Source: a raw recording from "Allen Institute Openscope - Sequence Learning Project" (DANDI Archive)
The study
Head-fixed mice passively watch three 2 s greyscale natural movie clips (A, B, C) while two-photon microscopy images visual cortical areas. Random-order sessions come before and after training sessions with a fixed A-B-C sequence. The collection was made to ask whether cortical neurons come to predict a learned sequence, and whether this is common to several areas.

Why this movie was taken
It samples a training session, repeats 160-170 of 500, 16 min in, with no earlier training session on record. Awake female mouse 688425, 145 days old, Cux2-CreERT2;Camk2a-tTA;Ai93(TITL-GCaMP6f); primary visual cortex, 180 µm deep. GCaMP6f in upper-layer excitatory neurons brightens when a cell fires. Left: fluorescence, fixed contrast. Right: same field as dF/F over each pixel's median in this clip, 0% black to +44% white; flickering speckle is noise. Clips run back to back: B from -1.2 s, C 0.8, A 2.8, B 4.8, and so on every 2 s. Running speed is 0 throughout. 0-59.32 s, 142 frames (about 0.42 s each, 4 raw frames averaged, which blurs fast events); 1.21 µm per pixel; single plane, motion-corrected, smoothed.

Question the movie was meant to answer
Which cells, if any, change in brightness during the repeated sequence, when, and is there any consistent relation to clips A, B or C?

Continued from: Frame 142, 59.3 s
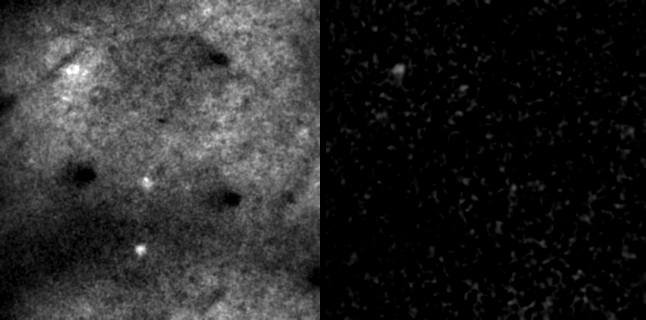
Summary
Layer 2/3 excitatory neurons combine visual input with recurrent excitation, inhibition and feedback; GCaMP6f reports their recent spiking, smeared over several hundred milliseconds. Activity here was sparse: typically two or three sites at a time, most firing for under a second before others replaced them.

Beneath this turnover the repeats were ordered. Seventeen of 96 active sites recurred within the same second of the sequence in at least four of the ten repeats, where shuffled timing gave about three. The pattern of active cells in one repeat identified the clip in 86% of frames from the other repeats' patterns (about 33% when shuffled). Response strength varied and some repeats failed, as in other V1 recordings where movie responses keep their time but change in gain (PMC8397750). Visual drive probably set the timing, and network state and inhibition the gain.

The broadest co-activation (13.0 s, about sixteen sites) began late in B and was not matched at later C onsets, but smaller groups did recur: one early in C (19.4, 25.2, 49.2 s), one in mid-A (10.1, 58.1 s).

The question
Yes, some cells relate consistently to each clip. C: the cell beside the upper steadily bright body fired in early C in eight of ten repeats, faintly in the other two, and was at baseline in the last sample of B. B: a lower-edge cell fired 0.4-0.8 s into seven of nine Bs sampled at that time, and a cell below the brightest cluster about 1 s into B in six. A: an upper-left soma responded in eight of ten, six in a row (27.3-58.1 s), but also late in C twice and late in B once; a second soma peaked in mid-A at 4.2, 10.1, 28.2 and 58.1 s. An upper-left edge cell fired late in C in six. The upper-central soma fired in early C and sometimes in B.

Fixed order alone cannot separate content from prediction. However, in this mouse's random-order session three days earlier, somata at matching positions already preferred the same clips: the early-C cell responded in all seven Cs and the lower-edge cell in six of eight Bs, and both A somata favoured A, after varied preceding clips. For these cells clip content is therefore sufficient; no learned order is needed. The mouse was running then, and cells were matched by position. No population ramp before C was evident.

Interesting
1. Two isolated bodies stay bright, with no dark nucleus, and show little activity; both are present on the other two days. They could be quiet neurons with high expression, or cells with GCaMP6f in the nucleus, which in other work accompanies weaker responses (PMC9699699). The cause is unknown. A nuclear marker and varied stimuli would test this.

2. Separated cells sometimes fired together without running. The mid-A and early-C groups recur at fixed clip times, so shared visual drive is likely. The larger 13.0 s event is not explained; arousal or recurrent excitation fits. Pupil size, whisking and field potentials, with randomised clips, could separate these.

3. Near-silence recurred at the A-to-B change: diffuse signal was below average in all nine sampled B onsets, with under one active site on average. Late A or early B may drive this population weakly, or recruit inhibition. I am fairly confident of the dip, not of its cause. Imaging interneurons and reversing clip order would test it.

